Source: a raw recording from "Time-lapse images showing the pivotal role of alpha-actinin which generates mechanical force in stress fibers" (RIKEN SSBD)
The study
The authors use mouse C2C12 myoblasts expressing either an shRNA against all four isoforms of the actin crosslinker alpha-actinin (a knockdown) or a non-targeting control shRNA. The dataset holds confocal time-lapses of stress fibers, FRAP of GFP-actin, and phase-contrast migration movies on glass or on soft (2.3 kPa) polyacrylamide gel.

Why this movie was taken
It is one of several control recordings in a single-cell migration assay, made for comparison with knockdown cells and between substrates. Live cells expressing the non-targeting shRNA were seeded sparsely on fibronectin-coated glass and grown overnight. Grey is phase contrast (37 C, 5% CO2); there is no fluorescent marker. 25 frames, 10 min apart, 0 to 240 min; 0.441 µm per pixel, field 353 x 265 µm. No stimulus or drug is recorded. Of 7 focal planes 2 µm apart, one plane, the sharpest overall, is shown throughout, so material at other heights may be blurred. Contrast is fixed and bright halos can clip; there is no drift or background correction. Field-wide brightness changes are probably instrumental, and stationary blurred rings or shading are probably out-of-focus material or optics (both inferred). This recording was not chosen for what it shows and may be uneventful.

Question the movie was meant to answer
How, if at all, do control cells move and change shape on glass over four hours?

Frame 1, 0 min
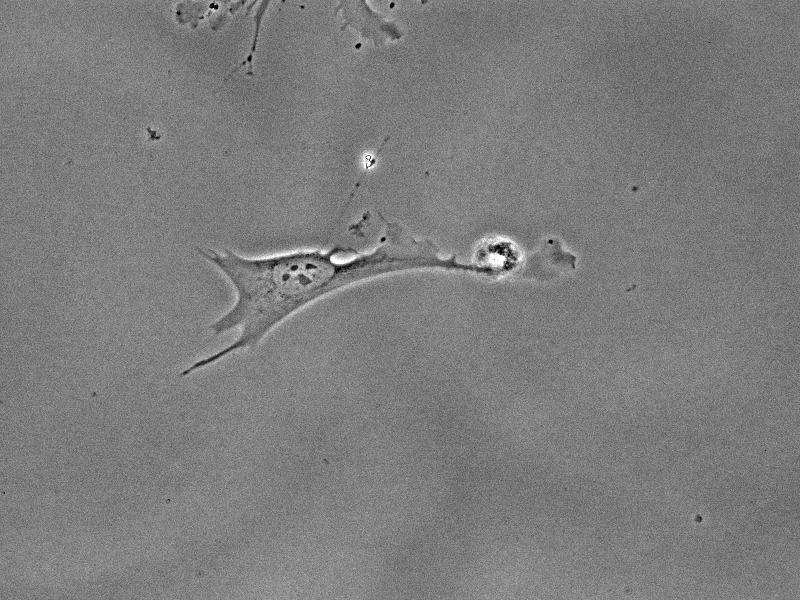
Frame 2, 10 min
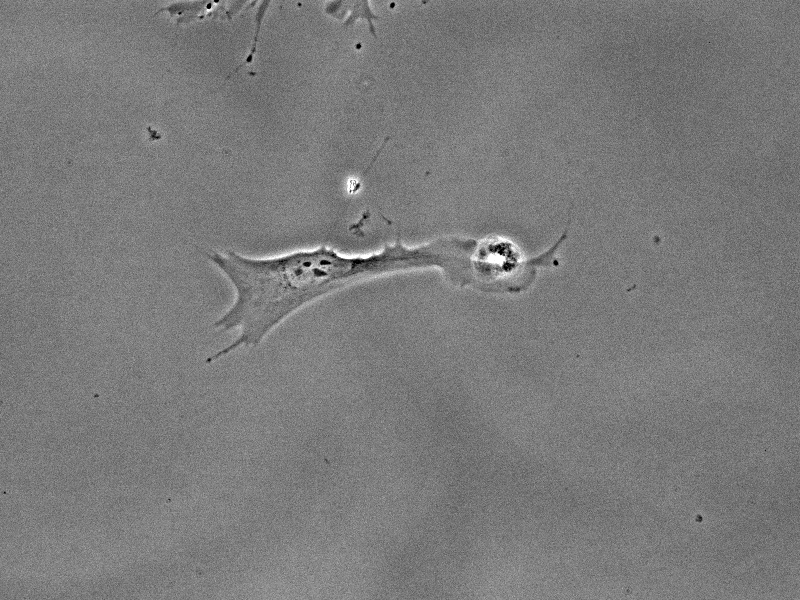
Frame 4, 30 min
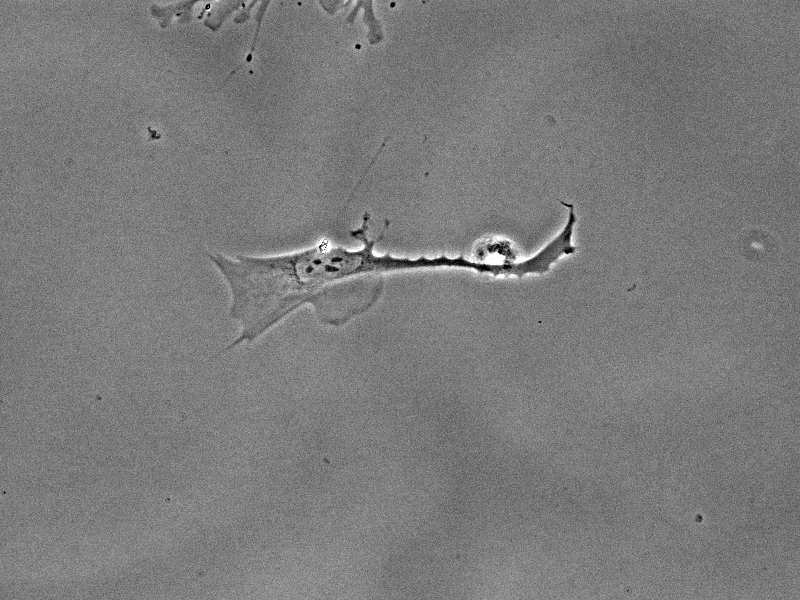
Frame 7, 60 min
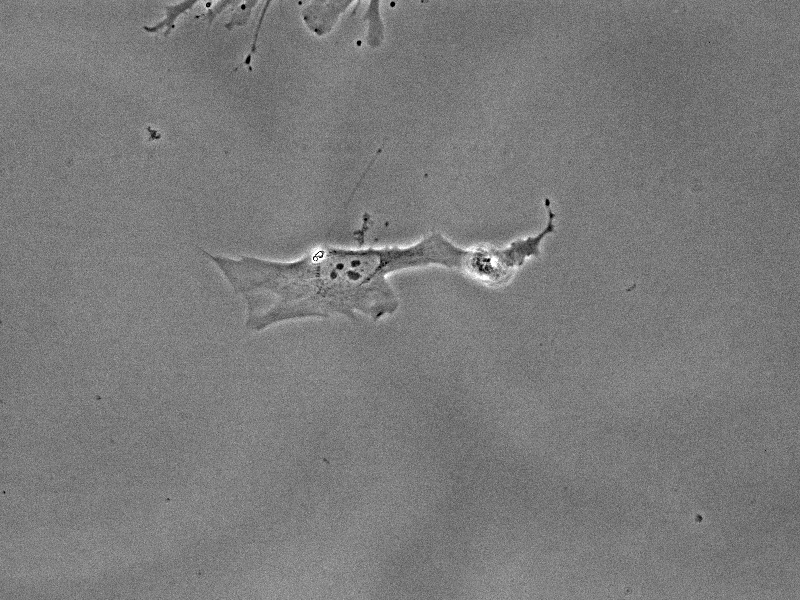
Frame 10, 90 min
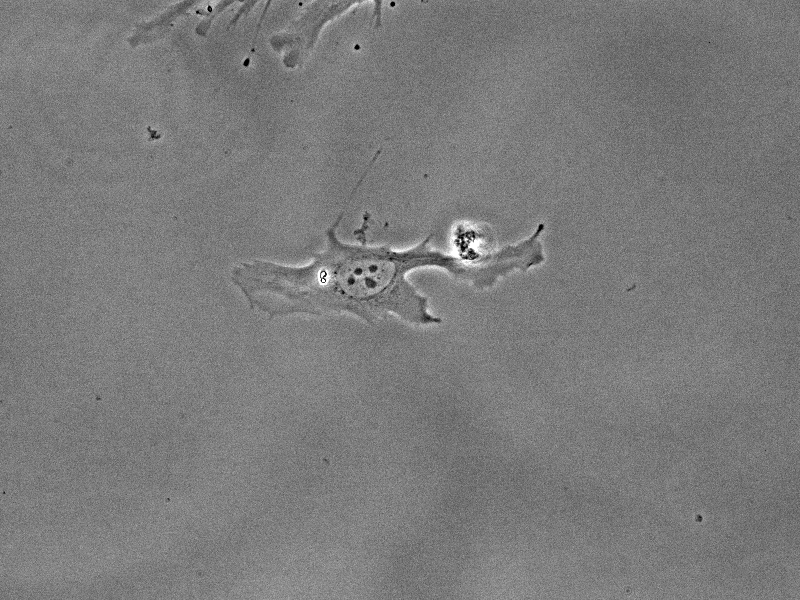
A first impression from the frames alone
Old strand shortens from its far end before the cell visibly joins it, then the cell re-extends along the same line and uses that side as an anchor. Seen: the strand's far end or bead creeps cellward from the first hour, by my estimate about 12 µm in all by 120 min. That is earlier than the 90-120 min slide in my notes. The new horn meets it at 90 min, and by 140 min an arm has pushed its tip back out by roughly 8 µm along nearly the same line. The tip then slides in again until 200 min. From 200 min a lamella fills the gap beside the strand and tightens into a rear corner. Inference: the strand was probably already a thin tensed tether of this cell, not an abandoned trace, and served as a pre-existing adhesive path. Retraction fibers guiding respreading is known after mitosis; during interphase migration it would be less expected. Chance overlap is possible because there is only one strand.

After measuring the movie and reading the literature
Cell refills its own thin tether
A thin strand beside one crawling mouse muscle precursor cell behaved like a living thread of that cell: its tip crept inward about 12 µm, the cell spread back out along it almost to the original end point, and the tip withdrew again, but whether the strand steered the cell was not tested.

Untested first: nothing here shows that the strand steers the cell, that it is under tension, or that its membrane is continuous. Those need labels, cutting and a count of protrusions on and off strands.

What is seen concerns one strand of one control myoblast. The strand is about 50 µm long. Its tip bead creeps inward about 12 µm between 20 and 120 min, half of it by 90 min, when the cell's horn first shows. A faint mark stays where the tip began, which excludes drift. By 140 min an arm has carried the tip back out about 10 µm, to within about 2 µm of its old position by one measure, although the bead itself stopped 3.7 µm short. The tip then withdraws again, and from 200 min a lamella fills the gap and tightens into a corner.

Was the strand already part of the cell? Averaged over 30-80 min, the line is detected in all 13 bins from the tip region to the cell's halo, and the bins checked nearest the cell exceed every parallel control line. Single frames agree fully at 0, 20 and 40 min and lose one to three bins at 10, 30 and 50-80 min. A bright particle also moves cellward on the strand line and ends on the cell, though drifting debris is not excluded. A live retraction fibre is therefore the best explanation (about 0.85). Shortening alone would not prove it, because detached pieces in a knockdown movie contract too.

Is it general? Refilling of a cell's own thinned process appears in all five other movies, but strand by strand in only 8 of 14, chosen by eye and unblinded. Six were never refilled, at least two were used and then left, one new arm grew beside its strand, and the main cell made lamellae away from its strand at the same time. That fits a process refilling from its root at least as well as guidance, so I put steering at 0.3. The full sequence was measured only once.

The movie is a single fixed plane without projection, which could blur the strand's near end but not make a bead move past a fixed mark.

The nearest paper opened shows lamellipodia advancing along filopodium shafts in fibroblasts; others show daughters respreading along retraction fibres and cells returning to their footprints. What remains new is the slow interphase sequence in one strand. The source paper could not be read; passages of the group's review do not mention it.

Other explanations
1. Abandoned trace met by chance (about 0.08). For: faint, a fixed mark remains, and detached pieces in knockdown 0203_8 contract unaided. Against: half of the creep precedes the horn, and the line reaches the cell's halo at 30-80 min.
2. Drift, focus or display artefact (under 0.02). Against: fixed mark and near-stationary debris.
3. Deposited footprint alone guiding the cell (about 0.05). For: the re-extended tip stops near the old mark. Against: does not explain the moving tip before contact.
4. Live tether with no steering: the same process simply refills from its root (about 0.55; it is a version of the main explanation, not an alternative to the tether). For: horn at the root, and off-strand lamellae form in the same cell at the same time, above right and on the lower flank.
5. The particle is drifting debris (about 0.2). For: 10 min sampling hides its path, floating debris crosses the field, and its halo centroid is up to 3.4 µm off the line. Against: positions lie along the strand and it stays on the cell.

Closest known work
Nearest: PMC4167701 (opened, passages). In spreading embryonic fibroblasts the lamellipodium advances along a filopodium shaft toward its adhesion. Same: a sheet grows along an existing thin adherent process. Differs: new filopodia, seconds to minutes; here a strand about 50 µm long that is refilled after at least 90 min.
PMC7614879 (opened, passages): daughter cells respread along retraction fibres into the mother's footprint. Same: fibre as path. Differs: after mitosis.
PMC8257581 (opened, passages): cells are drawn back to their own deposited footprints. Differs: whole-cell reversals, deposited material.
PMC2518865 (opened, passages): virus particles move cellward along filopodia and retraction fibres. Same as the particle here in direction; differs in size and label.
PMC10165398 (abstract only): interphase rounding with retraction fibres; not opened.
Left as new: only the interphase sequence of creep, refill to near the old tip mark, and second withdrawal, in one strand.

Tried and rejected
Not run: laser cutting, membrane or integrin labels and a seven-plane kymograph (not available here), and an on-line versus off-line protrusion rate (no blinded protrusion count was made), so guidance and tension are untested.
Against or unusable: patch phase-correlation drift was unstable. Darkest-point tracking after 120 min jumps to other cell parts. The width-based front in a check is noise-dominated in main and 0204_6 and only loosely agrees with frames in 0204_8; not used. The first continuity filter used only 8 offsets and left proximal bins weak in most frames; replaced by a check, where single frames still miss bins at 30 min (2 of 13), 50 (2), 60 (2), 70 (3) and 80 (3), and 10 min misses 1. The bead returned 3.7 µm short of its start. 6 of 14 strands were never refilled; in 0203_13 a new arm grew beside, not on, the strand.
Withdrawn from my first draft: knockdown file names were swapped, and 'does not depend on normal alpha-actinin' was too wide for two knockdown movies.
Processing: one fixed focal plane, no projection or averaging in the movie, fixed contrast. It cannot make a bead creep past a fixed mark, but out-of-plane strand or the cell's bright halo could hide or blur the proximal end. My 30-80 min mean could bridge a moving gap, though single frames at 0, 20 and 40 min show none.

